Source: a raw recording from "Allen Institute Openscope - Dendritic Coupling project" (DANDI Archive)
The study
Awake, head-fixed mice, free to run on a wheel, watch Gabor sequences and natural movies, first habitual and later with violated patterns. Two depths of visual cortex are imaged at once to ask whether coupling between apical dendrites and somata depends on how well visual input matches predictions.

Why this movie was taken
It is one recording of many, from a session with reversed playback; not chosen for its content. Female mouse 655580 (Rbp4-Cre;Camk2a-tTA;Ai93, 114 days), primary visual cortex. GCaMP6f in layer 5 pyramidal neurons brightens as calcium rises with activity. Left: nominal depth 21 µm, aimed at apical dendrites. Right: 341 µm, aimed at cell bodies. Bright cells may ghost between panels. Two-photon, 9.5 Hz, 3 raw frames averaged per frame (about 0.31 s), 0 to 50.12 s; motion-corrected and denoised by the authors; fixed contrast set separately per panel, gamma 0.7; scale not recorded. Movies: 'Touch of Evil' forward then reversed 0.8-9.8 s; 'flower' reversed then forward 10.8-19.8 s; 'Touch of Evil' reversed 20.8-29.8 s; 'flower' forward then reversed 30.8-39.8 s; 'worms' forward then reversed 40.8-49.8 s; blank screen between. Mean running speed per 2.5 s ranges from 5 to 47 cm/s, lowest at 5-12.5 s.

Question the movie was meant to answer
How does activity in each plane vary over time, and does it relate to the movies, playback direction, running or the other plane?

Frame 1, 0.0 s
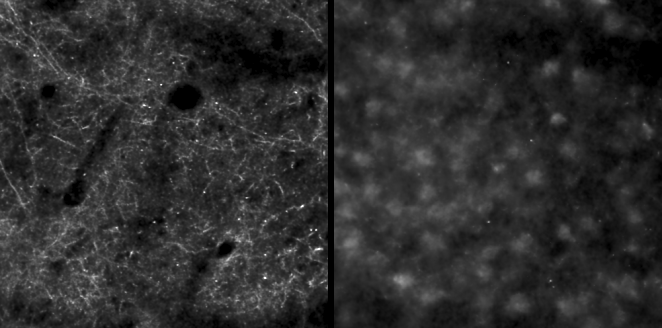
Layer 5 pyramidal neurons span almost the full depth of visual cortex: the soma sits deep and sends an apical dendrite up to branch as a tuft in layer 1. In general, somata and basal dendrites receive much of the feedforward visual drive, while tufts receive feedback and modulatory input. Back-propagating spikes and dendritic calcium spikes can link the two compartments, and the experiment asks whether that link depends on how well input matches prediction. GCaMP6f reports calcium in both, so firing should brighten somata, and local or back-propagated events should brighten dendrites.

In the superficial plane, tufts form a dense mesh of thin branches and bright points, some perhaps spines or dendrites cut crosswise; a few long processes cross the field. Blood vessels, which lack the indicator, leave round and elongated gaps. In the deep plane, somata appear as soft, rounded patches in a neuropil haze, a few brighter than their neighbours. Small sharp points there may be processes or ghosting from the dendritic plane.

The screen is still blank. No soma stands out strongly, which suggests modest activity, but one frame cannot separate firing from resting calcium or indicator level, and separate contrast settings prevent comparing brightness between planes.

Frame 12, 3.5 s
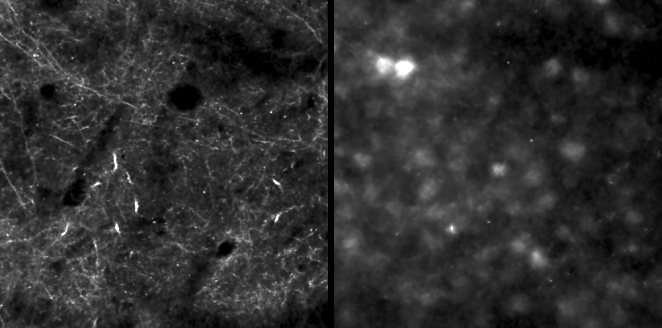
Layer 5 neurons fire sparsely and in turn as the forward movie begins, rather than rising together. Two somata brighten by 0.6 s, nominally before movie onset, so the screen alone need not drive them. A neighbour joins by 0.9 s, and other cells peak near 1.6 and 2.8 s. Most fade within about a second, as expected when spiking stops and calcium is cleared while GCaMP6f unbinds it.

By 3.5 s two adjacent somata, dim at 2.8 s, flare strongly, probably from spike bursts, and a smaller soma some distance away rises in the same frame. In the superficial plane, where only one short segment had lit at 0.9-1.3 s, several scattered dendritic pieces now brighten together. They may be branches of one or a few tufts passing through the thin focal plane, filled by back-propagated spikes or a dendritic calcium spike. The timing suggests coupling with the deep plane, but no branch can be traced to a soma. A small deep spot aligned with one lit dendrite may be ghosting.

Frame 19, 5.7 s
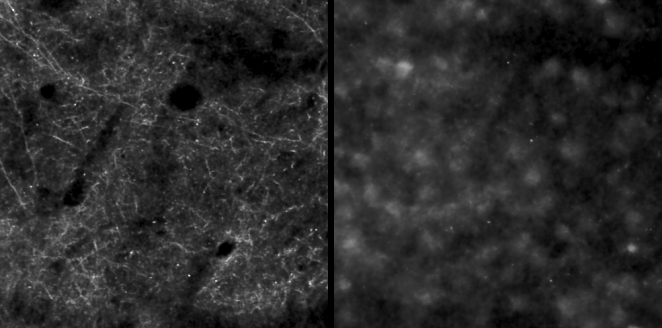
A second dendritic event follows the first and ends quickly, while the most active somata recover more slowly. At 3.8 s a long dendrite lights along its visible length within one frame, together with a branch near the opposite edge and fainter pieces near the large vessel. The scattered segments from 3.5 s are still lit but fade first, so these are probably different tufts or branches. A dendritic calcium spike or back-propagated burst could fill so much dendrite this fast; its direction is unresolved.

All these dendrites are back near baseline by 4.4 s, whereas one of the paired somata still glows at 5.7 s. Thin branches, with more membrane per volume, probably clear calcium faster, or that soma kept firing. Two other somata peak around 3.8-4.1 s, but none can be matched to the long dendrite. The small deep spot faded with its overlying dendrite, strengthening the ghosting explanation.

The later quiet overlaps slower running from 5 s, although the dendrites had already faded while the movie continued.

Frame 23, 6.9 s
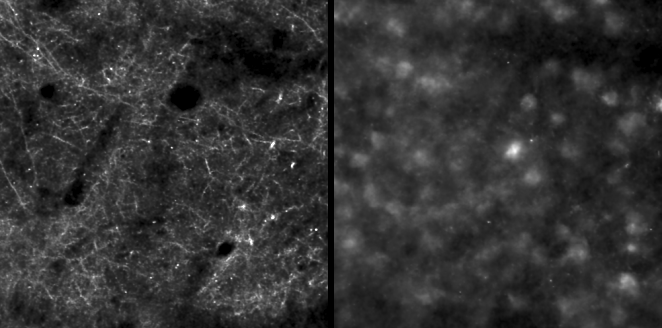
After a lull, a group of layer 5 neurons becomes active almost together, unlike the earlier one-by-one firing. Through 6.3 s there is little beyond one small soma that peaks around 6.0-6.3 s. At 6.6 s several somata on the same side of the field brighten within one frame, one showing a dim center that fits a nucleus excluding GCaMP6f. Another soma is still climbing and is brightest at 6.9 s, probably from continued spiking.

The dendrites join in: one spot starts at 6.3 s, more segments light at 6.6 s, and by 6.9 s a partly different set of short pieces is bright while one 6.6 s segment fades. Several tufts or branches are probably active in turn. Shared input could drive both planes without direct coupling. Faint deep specks align with lit dendrites, so are probably ghosts; the brightest soma has no such counterpart.

This burst comes during slow running, weakening running as an explanation for the lull. If the movie's halves are equal, reversal began near 5.3 s, making a later scene feature likelier than an onset response.

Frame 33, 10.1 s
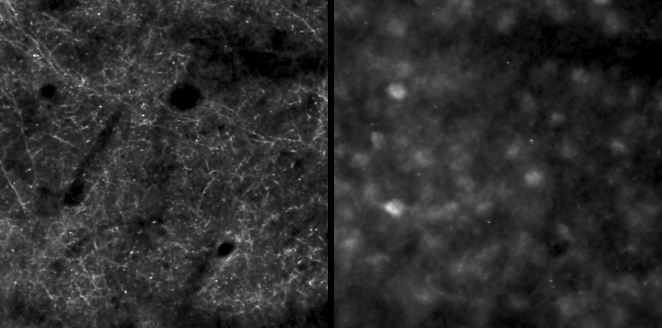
Layer 5 neurons go back to firing in turn during the reversed half of the movie, with one brief dendritic event in the sequence. The dendrites lit at 6.9 s are dark by 7.6 s, while the brightest soma fades more slowly. Another soma has flared by then, its neighbour follows by 7.9 s, and two further somata join by 8.5 s. Two somata brighten again after dimming, one by 9.1 s and another by 10.1 s, so they probably fired repeated bursts.

At 8.2 s a curved branch and several scattered pieces light strongly, having been dim at 7.9 s; they peak at 8.5 s, and only a faint beaded trace remains by 9.1 s. Spread along a branch suggests a dendritic spike or back-propagated burst rather than input to single spines. Two somata rise in the same window, but neither can be traced to these dendrites.

One previously dim soma flares abruptly at 9.8 s and is still the brightest cell at 10.1 s, though already fading. Its peak falls in the same frame as the blanking, which leaves little time for an offset response, so a late movie response or internal activity is likelier.

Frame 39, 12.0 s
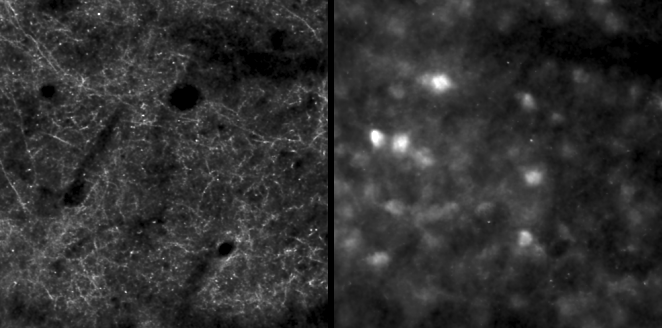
Layer 5 somata shift from firing in turn to a strong group response early in the reversed flower movie, while the sampled tufts stay almost silent. Before its 10.8 s onset, the brightest soma of 10.1 s is already fading and others take over, two of them rising at 10.4 s during the blank, so part of this firing cannot be a response to the new movie.

Two short dendritic pieces light by 11.0 s, are strongest at 11.3 s and dark by 11.7 s. Two well-separated somata peak around 11.0 s, but one was already climbing at 10.4 s and nothing links either to these pieces. At 11.7 s several somata brighten together, including a cluster of neighbours; most climb further by 12.0 s, when another joins.

This lag of over half a second is long for an onset response, so later scene content or internal drive is likelier. With running still slow, faster locomotion is not required. The lack of matching dendritic brightening suggests that somatic bursts need not fill the tufts, although these neurons' tufts may lie outside the thin focal plane.

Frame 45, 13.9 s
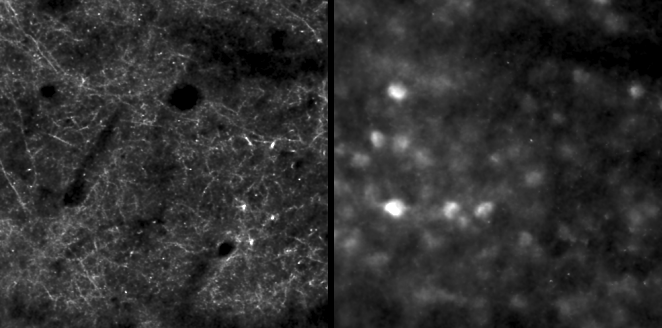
Layer 5 somata hand over from one active group to another, while two sets of tuft branches that fired earlier fire again. Two neighbours of the 12.0 s group stay bright through 13.6 s while most of the others fade, and another soma climbs from 12.3 s to peak near 12.6 s. At 12.6 s the curved branch and scattered pieces of 8.5 s light again, so one tuft has probably refired; they are nearly dark by 13.2 s, when a small branch point elsewhere brightens modestly.

At 13.6 s the short pieces that lit at 6.9 s return. One frame later, three somata flare together, and the 12.6 s soma rebounds sharply, probably with a second burst. Tuft calcium leading somatic calcium by a frame could fit apical drive recruiting bursts. Yet these somata did not fire with the same pieces at 6.9 s, so they are probably not the parent cells, and shared input is as likely. A soma at the field's edge had also already risen by 13.2 s.

Running leaves its slowest period around 12.5 s, so arousal may contribute. The movie is still probably in its reversed half, so a direction switch is an unlikely cause.

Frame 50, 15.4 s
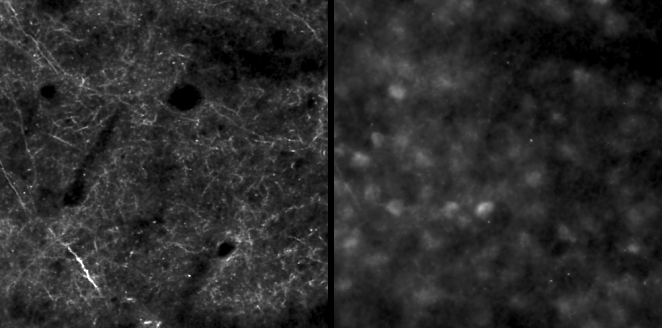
Layer 5 somata finish their group burst and go quiet, and then a dendrite fires with no matching rise in the sampled cell bodies. The dendritic pieces of 13.9 s are dark one frame later, while two somata in the burst are still climbing. One of these stays bright through 14.8 s, probably because it kept spiking, while its companions decay. A soma near the field edge joins late, strongest around 14.5-14.8 s, with no obvious dendritic partner.

At 15.1 s, as the somata fade, one dendrite begins to brighten along its length with short pieces at the field edge; by 15.4 s all are much brighter. They may belong to one tuft. A local dendritic spike could do this without somatic firing, but the parent soma may simply lie outside the deep plane.

If the movie's halves are equal, playback direction switches near 15.3 s. The dendrite's start at about that time leaves little room for a visual response to the switch, so earlier content or internal drive is likelier.

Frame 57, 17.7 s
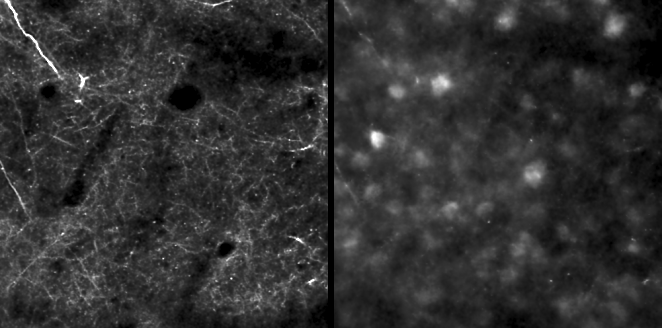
Layer 5 neurons pass through another lull and then fire as a group, with several dendrites joining in. The 15.4 s dendrite fades by 15.8 s, just as a small soma near the field edge flares and stays bright through 16.4 s. That soma lags the dendrite by a frame or two, but it also fired at 6.0 s under quiet tufts, so it is a weak candidate partner and the dendritic event may still have had no somatic partner in the deep plane.

The tufts then stay quiet until about 17.0 s. By 17.3 s the short pieces near one edge that lit at 11.0-11.3 s are strongly bright again, while a long process and its branch point begin to rise elsewhere; few somata have changed. At 17.7 s the long process is intense and about six somata flare abruptly, while the edge pieces stay bright, so different tufts are probably involved. Faint deep lines matching the bright processes are probably ghosts.

Tuft pieces lead most somata by about a frame, which could fit apical drive. Calcium also rises faster in dendrites than in somata (PMC6974354), so this lead does not settle the direction, and shared input fits as well. Two seconds after the presumed switch to forward playback, this is too late for a simple switch response.

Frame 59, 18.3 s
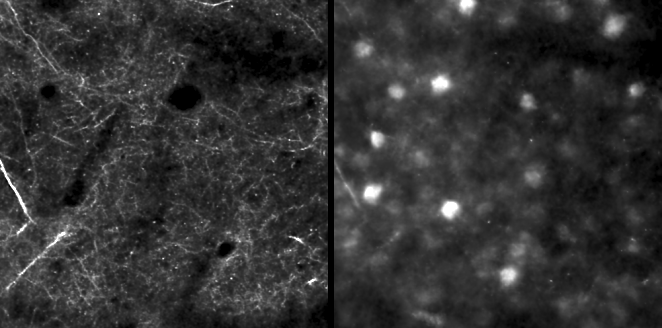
The layer 5 group burst widens into its largest recruitment so far, with about 14 somata active compared with eight or nine in earlier bursts, while dendritic activity passes to other branches. The long process that peaked at 17.7 s fades almost to baseline by 18.3 s. A process at the field edge, already rising at 17.7 s, and a previously dim diagonal branch nearby are both intense by 18.0 s. The edge process stays bright while the diagonal one begins to dim. Faint deep lines matching them are probably ghosts.

About eight somata climb at 18.0 s; two others flare one frame later, when no new dendrite lights, and some early responders are already fading. Staggered onsets suggest that cells receive their drive, or reach burst threshold, at different moments. The late flares could follow apical drive, but the somata that rose with the dendrites fit shared input equally well, and none can be matched to a branch. This is still probably forward playback, so a later flower scene or internal state could be recruiting the group.

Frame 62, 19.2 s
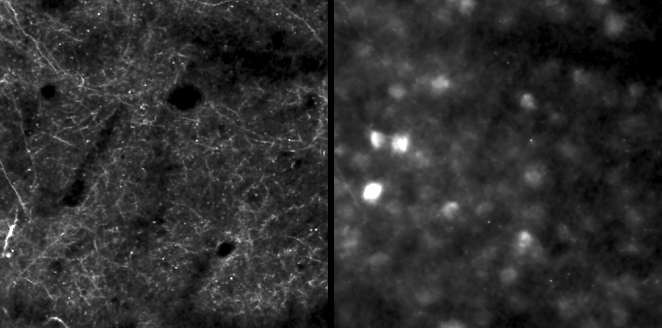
Layer 5 neurons end their broad group burst, and a smaller set of cells takes over while a new dendritic event begins. Most of the somata recruited by 18.3 s decay over the next second. The dendrites that were then bright drop faster: by 18.6 s the diagonal branch is near baseline and the edge process is down to about a third, which again fits quicker calcium clearance in thin branches.

One soma instead brightens further at 18.6 s and stays intense through 19.2 s, so it probably kept spiking, although display saturation hides its detailed course. Beside another persistent soma, a previously dim neighbour rises at 18.9 s and is bright by 19.2 s; a more distant cell climbs more weakly with it.

Short dendritic pieces near the edge of the tuft plane start at 18.9 s and strengthen alongside these somata. This could be coupling or shared input, since no branch can be traced to a cell. The flower movie is still playing, so its offset did not trigger this handover.

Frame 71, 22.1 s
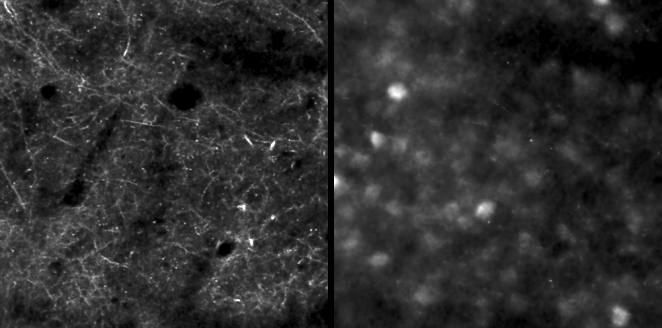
Layer 5 neurons keep firing through the blank screen, fade as the reversed movie begins, and then hand over to a new group. After the flower ends at 19.8 s, two well-separated somata are newly bright by 20.2 s, both of the persistent neighbours rebrighten, probably from further bursts, and short dendritic pieces flash near the field edge. This could be an offset response or internal drive.

At 20.8 s a branched dendrite is lit across its fork, and a soma at the field edge that began rising at 20.5 s is bright. That is at or before movie onset, too early for visual input to reach cortex, so neither is likely an onset response. The dendrite is nearly dark by 21.1 s, while the somata decay more slowly.

At 21.7 s, about 0.9 s into the movie, scattered dendritic pieces and a longer process light as two somata rise, and two more somata join by 22.1 s. Several of the pieces are the set that fired at 6.9 and 13.9 s, so the same tuft is probably active again. Two of these somata also fired around it at 13.9 s, but neither did at 6.9 s, so shared input remains at least as plausible as coupling.

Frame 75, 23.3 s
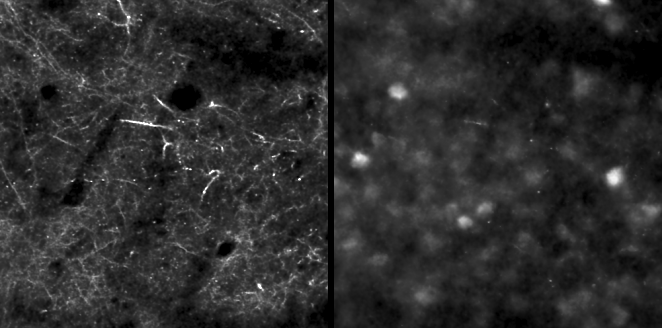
Layer 5 neurons replace the previous group with a new one, accompanied by one of the most extensive dendritic events so far. The short dendritic pieces of 22.1 s are dark by 22.4 s, while one soma brightens further and others fade. At 22.7 s a long straight process, forked and curved branches, and pieces around the large vessel light within one frame. The curved branch and its scattered pieces also fired at 8.5 and 12.6 s without the long process. Since calcium events confined to one branch made up under 3% of tuft events in other V1 layer 5 neurons (PMC6974354), at least two tufts are probably firing together here. One soma flares with them, and a neighbour of the persistent soma brightens too.

Another soma rises at 22.7 s, climbs sharply by 23.0 s and stays bright. The dendrites also remain bright through 23.3 s, longer than many earlier events, so prolonged dendritic spiking or repeated bursts are likely. This soma could be a partner of the long process, but not of the curved branch, since it was quiet at 8.5 and 12.6 s. Faint brightening of two of these somata at 22.4 s leaves back-propagation possible. By 23.3 s a different forked process has lit at the tuft plane's edge. Sharp deep lines match lit dendrites and are probably ghosts.

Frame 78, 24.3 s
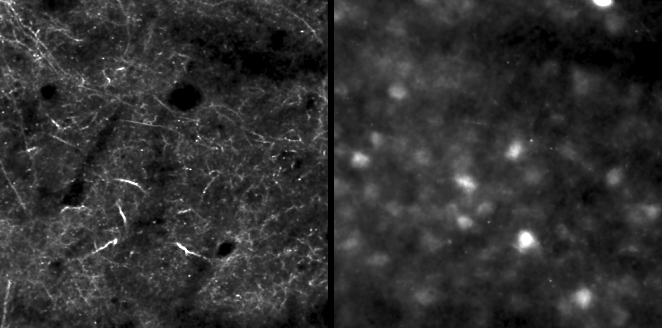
Layer 5 neurons end the extensive dendritic event and move to a new group, with a second set of branches firing elsewhere in the tuft plane. By 23.6 s the long process and the pieces around the vessel have mostly faded, and their candidate partner soma is declining. The curved branch, in contrast, is still bright at 23.6 s and fades at 24.0 s, which again separates it from the long process. The forked edge process also outlasts them, while a soma at the field edge brightens and stays intense through 24.3 s.

Another soma begins faintly at 23.6 s, before the new dendrites are visible. At 24.0 s it flares, with short proximal processes showing at its base, just as several separate dendritic pieces light together; most stay bright through 24.3 s. This order could fit back-propagation, but no branch connects them and shared input remains possible.

Two other somata flare at 24.3 s, and one near the field edge climbs from 24.0 s. One flaring cell overlaps a streak matching a lit dendrite, so ghosting probably adds to its signal. The film is well into continuous reversed playback, so no onset or direction switch explains this turnover.

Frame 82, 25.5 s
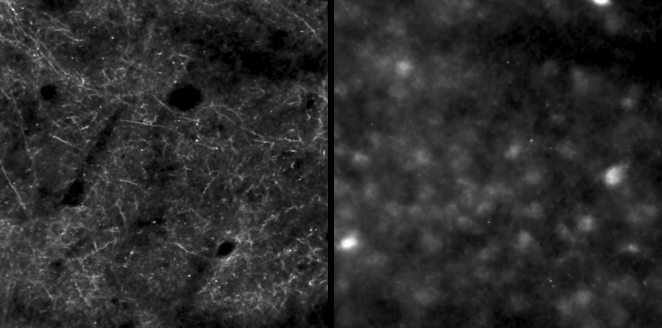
Layer 5 neurons let the group burst decay and fire again in a few new cells, and the sampled tufts fall silent after one last event. At 24.6 s most branches of 24.3 s are still bright, and a bundle of dendrites near the field edge lights for a frame as a previously dim soma flares. The dendrites are nearly back to baseline by 25.2 s, while that soma stays bright through 24.9 s and then fades. The soma with visible proximal processes drops sharply after 24.3 s, but still glows faintly at 25.5 s, so its spiking probably stopped and left calcium to clear.

A soma at the field edge is bright from 25.2 s, and by 25.5 s the candidate partner of 23.0 s has fired again, with a weaker neighbour. No dendritic event accompanies these later onsets, not even in the long process, which weakens that partnership. In other V1 layer 5 neurons, about 40% of somatic transients faded before reaching the tuft (PMC6974354), though these cells' branches may lie outside the superficial plane.

The elongated cell of 24.3 s fades with its matching dendrite, but it had risen a frame later than that dendrite, so a firing soma probably lies beneath the ghost.

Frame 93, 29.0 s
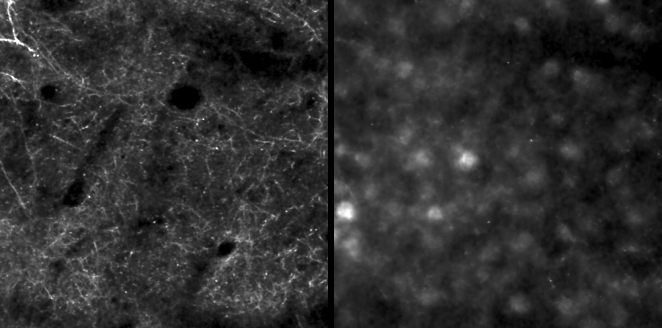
Layer 5 neurons return to sparse, staggered firing and then burst together with a dendrite late in the reversed movie. The somata that were bright at 25.5 s decay over the next second or two. Others take over in turn: scattered cells by 26.8 s, two neighbours strongest at 27.1 s and faded by 27.7 s, then three more widely spaced cells at 27.7 s, one of which had been climbing since 26.8 s. The tufts show little extended activity throughout, so these modest somatic responses have no visible dendritic counterpart.

At 28.4 s both planes are quiet. By 29.0 s a thick forked dendrite and a separate piece nearby are intense, and three previously dim somata have flared. The uniform lighting through the fork fits a dendritic spike or a back-propagated burst. One bright edge soma has no lit dendrite over it, so ghosting does not explain it, but nothing traces it to the fork. Shared input remains possible. The movie is still playing, so this is not an offset response.

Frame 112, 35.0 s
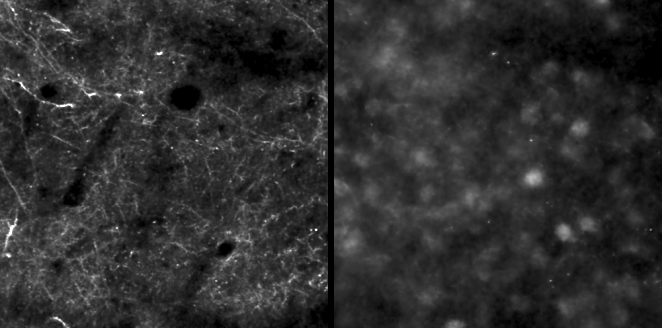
Layer 5 neurons fire with a changing set of tuft branches around the blank screen, quiet down during the flower movie, and later fire in both planes again. At 29.3 s, while the movie still plays, a branch beside the small vessel and aligned pieces between the vessels light as one central soma rises; both peak at 29.6 s, so the 29.8 s offset did not start them. Branches along the edges join at 29.9-30.3 s. Two edge somata rise at 30.6 s, just before movie onset at 30.8 s, so their firing cannot have started as a response to it.

At 31.2-31.5 s several segments that lit at 3.5-3.8 s return, and the smaller soma that rose with them then flares again, so they may belong to one neuron. The tufts are quiet from 31.8 to 34.0 s. Somatic firing drops to little by 33.1 s, then several cells brighten at 34.0 s without clear dendritic partners.

At 34.7-35.0 s, just before the presumed direction switch, scattered dendrites light, and the small-vessel branch again rises with the central soma, making this pair a candidate neuron too. A soma at that spot fired at 20.2 s with the branch dark, but its more wedge-shaped outline may mean an overlapping neighbour. A sharp deep spot matching one dendrite is probably a ghost.

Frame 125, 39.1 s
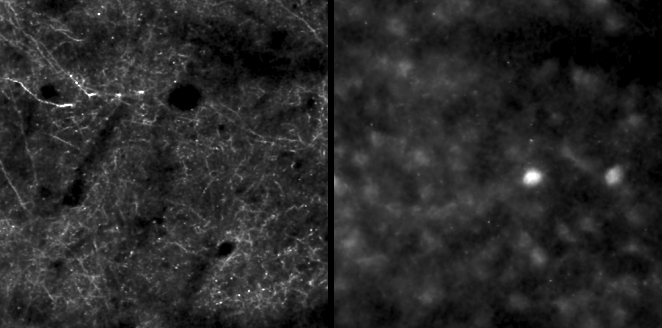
Layer 5 neurons fire in turn through the presumed reversed half of the flower movie, and several somata become active with the same dendrites as before. The small-vessel branch and the central soma peak together at 35.3 s; the branch is nearly dark by 35.6 s while the soma still glows. Another soma starts at 35.3 s and is intense by 35.6 s. It began in the frame of the presumed direction switch, too soon for a convincing visual response. At 36.9-37.2 s a different soma and short dendritic pieces at the field edge light in step, beside another cell that had started earlier.

The central soma and its branch rise together at 37.8 s and are strong at 38.1 s. The branch dips at 38.5 s, then both are strong again at 38.8-39.1 s, so two somatic bursts probably each had a tuft event. At 37.8-38.1 s the segments of 31.5 s also relight with their own candidate soma. These repeated pairings make two single neurons likelier than chance overlap. With each pair rising in the same 0.3 s frames, they cannot separate back-propagation from a dendritic spike boosting the burst.

Running slows after 37.5 s, so these events do not need fast locomotion. Another soma is also bright at 39.1 s but was not at 35.0 s, making it a weaker match.

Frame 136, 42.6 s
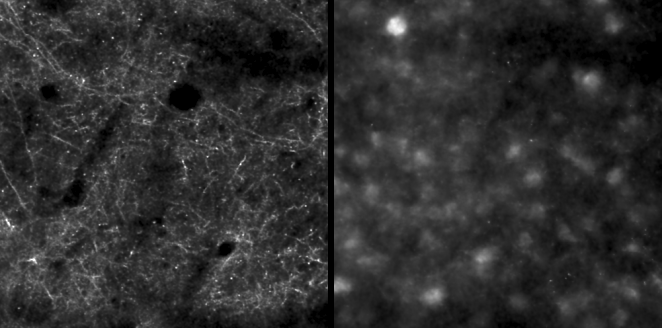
Layer 5 neurons finish the paired event, stay mostly quiet through the start of the worms movie, and then recruit a different group. By 39.7 s the paired dendrites have gone dark while the central soma is still bright, then decays over the next second or so. Its weaker companion drops sooner, so the central cell probably kept spiking or held more calcium.

At 40.0 s, just after blanking, the curved branch and scattered pieces that fired at 8.5, 12.6 and 22.7 s light once more, and one small edge soma brightens at 40.3 s. The dendrites are dark by 41.0 s, but the soma glows through 41.3 s. An offset response is possible, but this tuft also fired in mid-movie, so internal drive could explain it.

Little new firing appears at 41.0-41.3 s, so movie onset evokes no obvious group response here. At 41.9 s a short dendrite and a few small somata brighten; by 42.6 s several other somata, one intense, are active. Among them the soma of 37.2 s rises with the same edge pieces as then, making them a candidate pair; other short dendrites have no evident partner. This later recruitment fits scene content or internal state better than onset.

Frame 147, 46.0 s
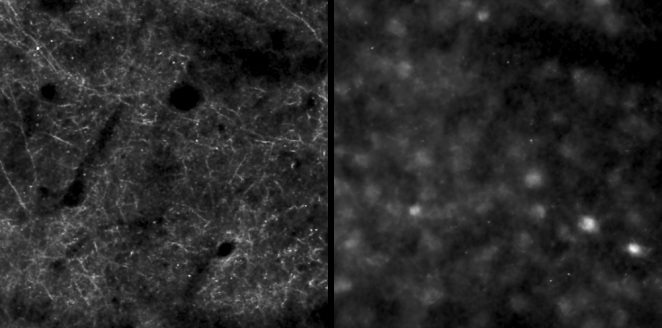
Layer 5 neurons let the 42.6 s group decay, fire sparsely through a lull in the tufts, and then produce another event in the central soma and its branch. The edge dendrites are dark by 43.2 s, while the intense soma fades over about a second. Meanwhile a soma near the opposite edge climbs to a peak around 43.8-44.1 s with no extended dendritic activity, another case of somatic firing without visible tuft calcium.

At 45.1 s the branch beside the small vessel lights with the aligned pieces between the vessels, and the central soma flares with them, just as at 29.6, 35.3, 38.1 and 39.1 s. By 46.0 s the dendrite is dark and the soma is nearly back to its earlier level, so both probably had one short burst. This fifth joint event makes a single neuron the likeliest explanation, though no connection is traced. It starts just before the presumed direction switch near 45.3 s, so it is not a response to it; another soma had already risen at 44.8 s.

Another soma, just rising at 45.4 s, is bright by 46.0 s, and the edge soma rebrightens, both while the tufts are quiet. These later rises could include a response to the switch, but one trial cannot show it.

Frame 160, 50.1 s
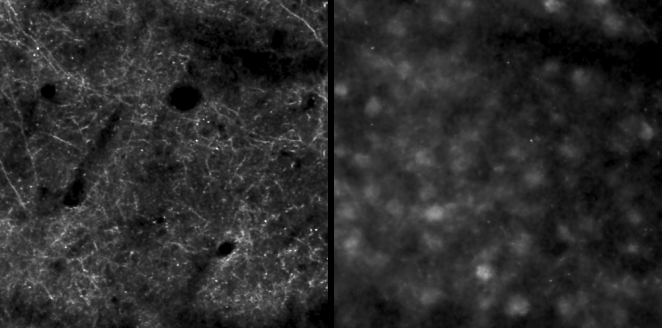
Layer 5 neurons fire mostly in turn through the end of the worms movie, with one repeated soma-dendrite pairing and one brief, intense event in a long tuft branch before offset. The two bright somata of 46.0 s fade, one more slowly, while a soma at the opposite edge flares by 46.7 s. At 47.0 s the edge pieces of 37.2 and 42.9 s light strongly, and the same soma as then flares with them; the pieces fade within a frame or two and the soma has mostly decayed by 47.9 s. Three joint events with none apart make these a likely single neuron.

At 48.9 s the 46.7 s soma rebrightens, probably with a second burst, and another edge soma begins to rise. At 49.2 s a long dendrite is lit along its visible length and both cells are near their peaks; the dendrite is near baseline by 50.1 s. Soma-first timing fits back-propagation, but the first soma had flared at 46.7 s with this branch dark, and no branch connects them. The matching deep line is probably a ghost.

One of the somata bright at 50.1 s was already rising at 49.5 s, before the 49.8 s offset, so blanking cannot have started its activity. Across the recording, the planes often coincide but also act separately, and single presentations cannot establish movie, direction or running effects.

